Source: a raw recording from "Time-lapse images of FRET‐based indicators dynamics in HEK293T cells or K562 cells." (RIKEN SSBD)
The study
Clustered protocadherins are cell-surface adhesion proteins involved in neuronal self-recognition. Two separately transfected populations of live human HEK293T cells were mixed and imaged 24 h later. Here one expresses mouse protocadherin γB2 with the donor mTurquoise2 in EC1; the other expresses a chimera (γB2 with EC2-EC3 from γA3) with the acceptor Venus in EC5. Both lack the intracellular domain and have optimized linkers.

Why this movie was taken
It is one of a set of close-ups of donor-acceptor cell contacts, made to compare matched with mismatched protocadherin pairs and original with optimized linkers. This one pairs γB2 with the chimera. Top, cyan: donor (405 nm excitation). Bottom, yellow: acceptor excited directly at 515 nm, not a FRET channel. Both panels show the same 27.6 x 7.2 µm field. Single confocal plane, 60 frames about 1.04 s apart (0 to 61.1 s). Between frames 10 (9.3 s) and 11 (10.4 s), a brief 515 nm pulse was aimed at an undrawn 2.8 µm circle, 31% from the left and 42% from the top of each panel. In this assay, donor brightening there would indicate FRET. Lightly smoothed, enlarged 3x, fixed contrast per channel, no drift or fading correction.

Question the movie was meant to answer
Does the donor signal at the targeted spot change after the pulse, or not, and how does the acceptor signal behave there and elsewhere over the minute?

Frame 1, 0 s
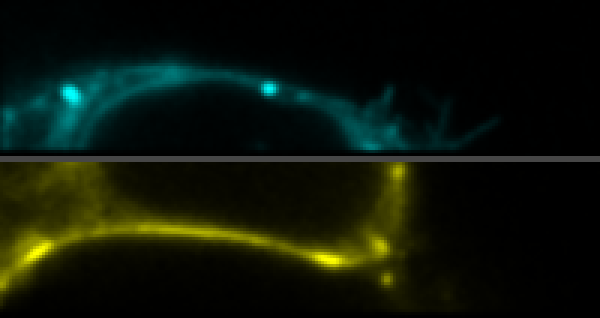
Two HEK293T cells face each other: one carries γB2 tagged with mTurquoise2 at its outermost domain, EC1, the other the Venus-tagged chimera. In clustered protocadherins generally, EC1-EC4 of matching partners on opposing cells bind antiparallel, EC1 against EC4 and EC2 against EC3. This would bring an EC1 donor near a membrane-proximal EC5 acceptor. The chimera's γA3 EC2-EC3 should clash with γB2, so little trans pairing, and little FRET, is expected. Bleaching Venus tests this: a donor that had been losing energy to Venus should brighten.

No pulse has been given, so this is the baseline. The acceptor cell shows a strong, continuous membrane line along the apparent contact, with denser patches and weaker diffuse signal inside, probably protein in the secretory pathway. The donor cell's membrane follows a similar arc, more weakly, with bright puncta that may be clusters or vesicles and an inner rim around a dark area, probably ER around the nucleus. Donor-labelled filopodia-like processes extend beyond the contact. The targeted site lies on the acceptor line, where Venus is plentiful enough to bleach. The neighbouring membranes show apposition only; stronger acceptor signal there could reflect enrichment or an edge-on membrane, so binding remains untested.

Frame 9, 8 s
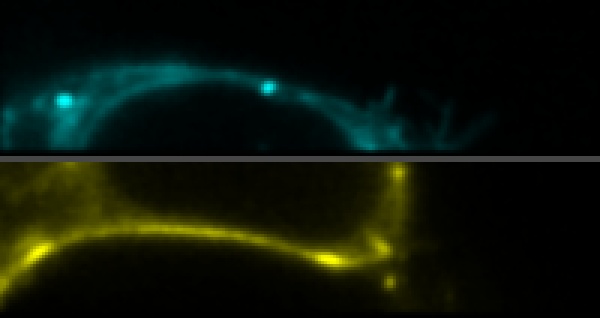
The contact stays stable through this baseline, while traffic inside or on the donor cell continues. The chimera's Venus-labelled membrane line keeps its course and dense patches, and the donor membrane at the targeted site shows no clear jump, so a step after the pulse would stand out against a steady starting level.

A small γB2-mTurquoise2 punctum comes into view beside the large bright one by 3 s, barely moves until 4 s, then heads toward the contact membrane, about 0.6 µm by 5 s and another 0.3 µm by 6 s, and is gone by 7 s. A pause followed by a run at roughly 0.5 µm/s suggests a transport vesicle, perhaps driven by a motor on microtubules. Its loss close to the cell surface could mean that it fused with the membrane or left the focal plane; one plane cannot tell. The larger punctum jiggles and rounds up, like a tethered vesicle. The longest donor process blurs and dims along its length without clearly shortening, which favours tilting out of focus over retraction. All this lies outside the target, so it should not mimic FRET recovery there.

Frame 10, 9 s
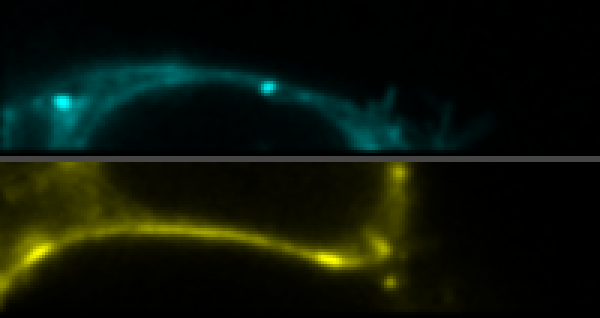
The contact is essentially unchanged in this last frame before the pulse. The acceptor cell keeps its continuous line of Venus-tagged chimera through the targeted site, with the same dense patches on either side. The donor cell's γB2-mTurquoise2 there shows no change beyond frame-to-frame flicker. The baseline is therefore usable: a clear, lasting donor rise at the site after the pulse would need explaining, while a flat trace would fit the weak trans pairing expected for mismatched EC2-EC3.

Away from the target, the large donor punctum shifts only about 0.1 µm, which fits confined jiggling, probably of a tethered vesicle, rather than directed transport. The second bright donor punctum stays in place, and the processes keep their layout. These small movements say nothing about trans binding, which remains untested until Venus is bleached.

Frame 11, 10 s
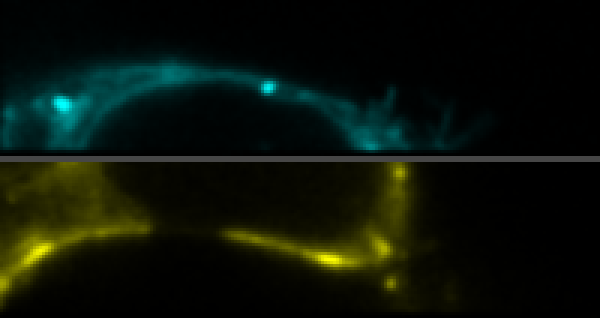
The pulse has switched off nearly all the Venus, about nine tenths, in a short stretch of the acceptor cell's contact membrane, leaving the chimera protein there but unseen. The gap appears within one frame and spans about 3.5 µm, somewhat wider than the 2.8 µm target. Such speed and placement mean photobleaching, not endocytosis or membrane rupture. The dense Venus patches farther along the membrane remain, while the line within about 1 µm of the gap loses some 15-30%, more probably from the fringe of the pulse than from exchange by diffusion, because the gap's borders are sharp.

The key observation is that γB2-mTurquoise2 opposite the gap shows no step: it stays within about 2% of its baseline average. If many donors had been losing energy to Venus, they should have been released at once. In matched γB2-γB2 contacts recorded the same way, the donor membrane rises by about 40-50% in this very frame. The mismatched contact therefore shows little or no FRET, as expected if the γA3 EC2-EC3 prevents trans pairing. It does not exclude a signal of a few percent, or binding with the fluorophores too far apart. The donor arc and its puncta otherwise persist, so the pulse did not visibly disturb the contact.

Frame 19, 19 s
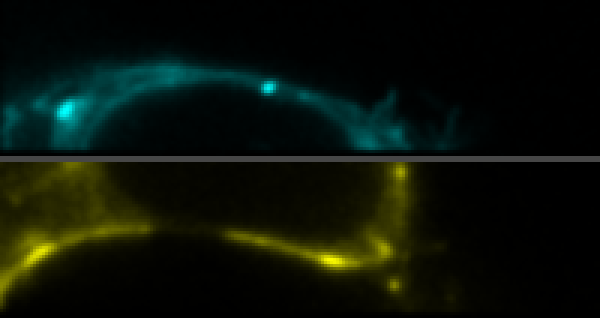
The acceptor cell barely refills the bleached stretch with fluorescent chimera: a faint Venus line returns across the gap, by only a few percent of the original signal, within about 3 s of the pulse and then levels off to 19 s. It rises evenly at the gap's centre while the edges stay sharp, so it is not a front spreading in from the sides. A small fast-moving pool, or some Venus recovering from a temporary dark state, would fit. A freely diffusing membrane protein would probably have refilled and blurred much of the gap in nine seconds, so most chimera molecules here seem slow or held, perhaps by same-cell (cis) clustering or crowding. The dense patches also persist.

The donor membrane opposite shows no lasting rise in γB2-mTurquoise2 from 10 to 19 s. Because Venus stays mostly off throughout, this strengthens the reading of little detectable FRET. Slow exchange alone does not show trans binding.

Elsewhere, the large donor punctum creeps about 0.5 µm until 16 s, stretches at 18 s, then moves back about 0.5 µm within a second, suggesting a vesicle under competing motor or tether forces rather than simple jiggling. The longest donor process fades, blurring as it goes, probably by tilting out of plane. Beyond the contact, the acceptor cell slowly extends a thin Venus-labelled process, probably a filopodium.

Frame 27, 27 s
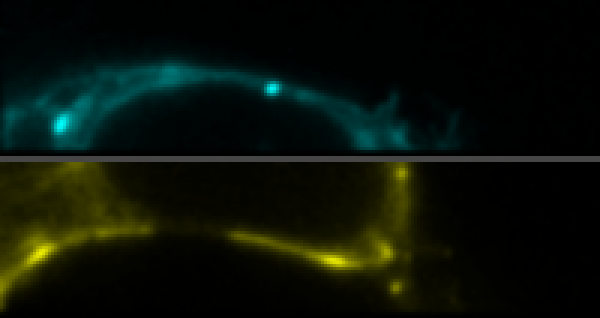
The acceptor cell has hardly refilled the bleached stretch further: the chimera's Venus line there stays very faint, with distinct edges, 17 s after the pulse. This strengthens the case for a large, slowly exchanging chimera pool. The construct lacks its intracellular domain, so direct cytoskeletal anchoring is unlikely; crowding or extracellular cis interactions are better guesses, since γB2 ectodomain fragments dimerize in cis through EC6 (PMC5106212).

Opposite it, the donor membrane shows no sustained γB2-mTurquoise2 rise. A denser donor patch at one edge of the target changes shape slightly, within ordinary flicker, so the weak-FRET reading stands.

The large donor punctum makes a clear reversal. It moves about 0.4 µm toward the contact by 22 s, then about 1 µm back into the cell by 27 s, fastest between 25 and 26 s at roughly 0.4-0.5 µm/s. That speed fits microtubule motors and supports a vesicle under opposing pulls. In the acceptor cell, a faint Venus spot shifts slightly and disappears after 22 s, probably a vesicle leaving focus.

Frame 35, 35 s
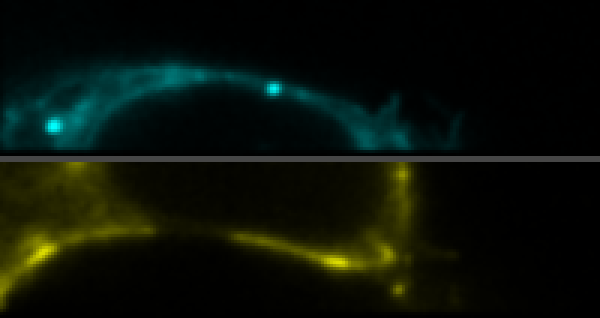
The chimera in the acceptor cell's contact membrane still barely exchanges. Twenty-five seconds after the pulse, the bleached stretch carries only a trace of Venus, and both borders are as sharp as just after it. By rough estimate, even diffusion at 0.005 µm²/s would by now have about doubled their width, so the molecules that make up most of the line are slower than that. Cis interactions or crowding remain plausible. Ordered assembly is another possibility: γB4 lacking its intracellular domain forms zigzag arrays between cells (PMC11830823). Trans binding to other partners is not ruled out.

On the facing donor membrane, the denser γB2-mTurquoise2 patch by the target looks slightly extended only at 34-35 s, within flicker. With Venus still off, there remains no sign of released donor energy, so FRET here is small or absent.

The large donor punctum continues about 0.4 µm into the cell by 28 s, returns part way by 30 s, creeps sideways, then slows and rounds up by 34-35 s. This suggests a vesicle losing its motor drive or becoming tethered. The second donor punctum stays on its membrane arc, and the acceptor cell's thin process keeps lengthening.

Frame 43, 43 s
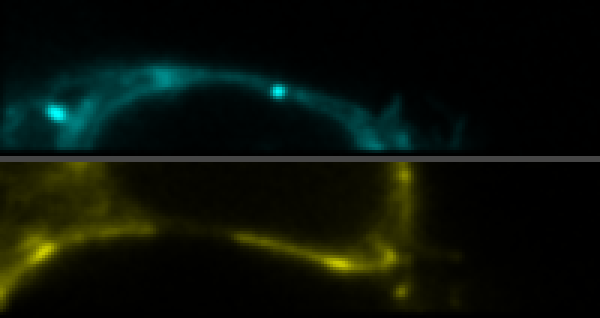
The acceptor cell's chimera remains slow to exchange. Thirty-three seconds after the pulse, the bleached stretch carries only a thin trace of Venus between two clear borders. Venus on the unbleached contact is now about a fifth dimmer than just after the pulse, probably from imaging, so the absolute recovery is a little underestimated, but the sharp borders still argue for slow mixing.

On the donor side, the γB2-mTurquoise2 patch near the target's edge gathers into a denser knot and shifts about half a micrometre away from the target's centre until 41-42 s, then partly returns. That local rearrangement, without a lasting rise across the target, suggests moving membrane or vesicles rather than released donor energy, so FRET remains small or absent.

The large donor punctum jitters until 41 s, then moves about 0.6 µm toward the contact, fastest at the end, and elongates. The pause at 35 s was therefore temporary, fitting a vesicle re-engaging a motor. The second punctum creeps about 0.2 µm along the membrane arc, partly explained by a slight common shift.

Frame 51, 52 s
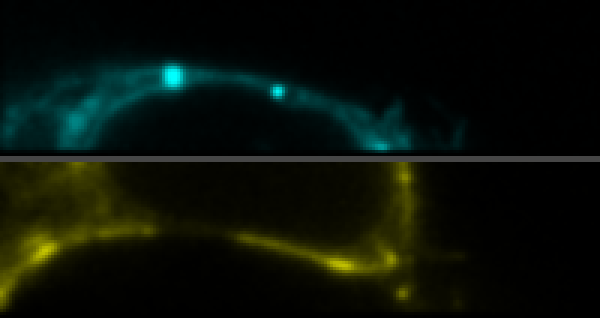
A compact, γB2-mTurquoise2-rich structure, probably a vesicle or membrane cluster, now forms in the donor-side target area. The patch near the target's edge is denser by 46-48 s, tightens into a spot at 49 s, and from 50 s is a very bright punctum about half a micrometre closer to the target's centre, where it stays at 52 s. Averaged over the target, donor signal rises by at least 40%, as much as FRET release would give in a matched pair. FRET is nevertheless an unlikely cause: the rise starts some 37 s after the pulse and stays a single spot, while the neighbouring donor membrane in the target does not rise. Donor traffic can thus mimic a FRET response in an averaged signal.

The large donor punctum shifts about 0.4 µm, elongates at 49 s and is gone a second later, most plausibly by leaving the focal plane; a nearby donor patch brightens briefly as it goes. It did not become the new spot, which lay more than 5 µm away and was already forming. Another dense donor patch near the processes brightens from 50 s.

The acceptor cell's chimera gap persists with clear borders, still indicating slow exchange.

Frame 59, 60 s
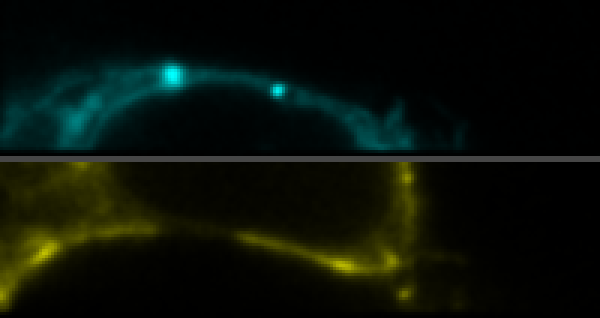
The late donor rise at the target remains a local γB2-mTurquoise2 accumulation, not a membrane-wide response to Venus bleaching. The bright punctum keeps within about 0.1 µm, dims slightly at 55-57 s and recovers by 59-60 s, as a vesicle or cluster held near the membrane might do while wobbling through focus. The donor membrane beside it stays weak. The second punctum is stationary, while a dense donor patch near the processes fades by 57 s, probably by dispersing or leaving focus.

Fifty seconds after the pulse, the chimera has still not refilled the gap. Both borders hold their place within about 0.05 µm over these eight seconds and stay as sharp as just after the pulse, so there is no sign of chimera spreading in from either side. The dense patches on both flanks persist.

Overall, bleaching produced no prompt donor rise, so this mismatched pair shows little or no detectable FRET. The assay itself works: matched γB2-γB2 contacts recorded the same way gain about 40-50% donor signal at once. The flat response here therefore fits poor trans pairing, though a few percent of FRET could escape notice.

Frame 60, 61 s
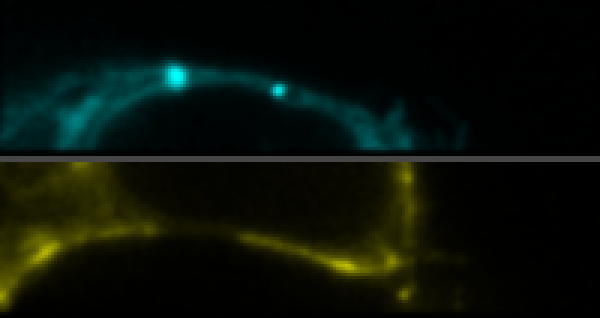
The contact ends the minute essentially unchanged. In the donor cell, the bright γB2-mTurquoise2 punctum moves about 0.2 µm along the membrane arc toward the target's centre, while the second punctum barely moves. It is therefore mainly this structure's own motion, probably a vesicle or cluster loosely held near the membrane. Farther back, two dense donor patches look more continuous, but within frame-to-frame flicker.

The acceptor cell's bleached stretch still carries only a trace of Venus, 51 s after the pulse, while the dense chimera patches on either side remain. Most of the chimera here exchanges slowly; what holds it is unknown.

The donor membrane at the target never brightened promptly with the bleach, and its only lasting rise is the late punctum, best explained by local movement or accumulation of donor protein. This contact thus gives no clear evidence of FRET, consistent with the mismatch but not proof that binding is absent.

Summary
Clustered protocadherins on opposing cells generally pair antiparallel through EC1-EC4, with EC2-EC3 largely setting specificity (PMC5001838). Here the chimera's γA3 EC2-EC3 mismatches γB2, so weak pairing was expected. Over 0-9 s, the donor membrane (γB2-mTurquoise2) and acceptor membrane (Venus chimera) lay stably side by side. By 10 s the pulse had switched off Venus along about 3.5 µm of contact, without a clear donor response. The gap kept only a faint Venus line to 61 s and its borders stayed sharp, so most chimera exchanges very slowly.

The gap was not static. Its border nearer the acceptor cell's free side moved outward about 0.6 µm between 10 and 61 s, together with the neighbouring dense patch. The other border moved about 0.3 µm the same way, so the gap widened to about 3.7 µm.

Donor traffic continued: a large punctum reversed direction at 22-28 s and left view between 49 and 50 s, the longest process blurred away by 27 s, and a bright punctum formed in the target at 47-51 s and stayed. The acceptor cell meanwhile extended a thin process beyond the contact by over 1 µm.

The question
Answered for this contact: no prompt donor change. Between 9.3 and 10.4 s Venus at the target fell to about a tenth, yet the donor membrane changed by only about 1%, within flicker. In two matched γB2-γB2 contacts recorded the same way it rose at once by about 40-50%, and in a chimera-chimera contact by about 20%; two other mismatched contacts changed by 1-4%. Until about 45 s the donor at the target held roughly level while donor elsewhere on the contact faded by 10-15%, a slow relative gain unlike a FRET step. The donor rise at 47-51 s, which lasted to 61 s, was one compact spot, far too late for energy released by bleaching; local donor accumulation explains it better.

Venus in the gap regained a few percent within about 3 s, then almost nothing. Elsewhere the line and patches persisted, shifting and dimming by about 30% by the end, probably from imaging. FRET is therefore small or undetectable here. This fits poor trans pairing, but binding too weak, too rare or too distant for FRET is not excluded.

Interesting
1. Slow exchange on a moving contact. The shift toward the free side grew along the contact, from about 0.3 µm at the far dense patch to 0.7 µm at the near one, and the second donor punctum moved about 0.5 µm. Simple drift would move everything equally, so the membranes may be stretching or sliding together, carrying poorly mixing chimera. The shift is fairly certain, its cause is not. Ordered arrays are one possible brake, as seen for γB4 without its intracellular domain (PMC11830823). Test with a membrane dye, unbleached landmarks, and FRAP at contact-free membrane or with a cis-interaction mutant.

2. Late donor punctum. γB2 may have gathered into a vesicle or a surface cluster. Its centre lies some 0.3-0.4 µm to the donor side of the Venus line, which slightly favours a vesicle. Averaged over the target it adds at least 40%, as much as a matched FRET response, so timing and shape matter in this assay. A link to the pulse is unlikely. Test with z-stacks, endosome markers, a surface-only label, and mock pulses.

3. Unmatched enrichment. The dense Venus patch toward the free side faces only weak donor membrane, and the second donor punctum has no Venus counterpart. This suggests that each cell concentrates its protein independently, as weak trans pairing would allow. Confidence is moderate, since edge-on membrane can also look dense and the punctum may be a vesicle. Test with 3D colocalization against matched pairs and a neutral membrane marker.

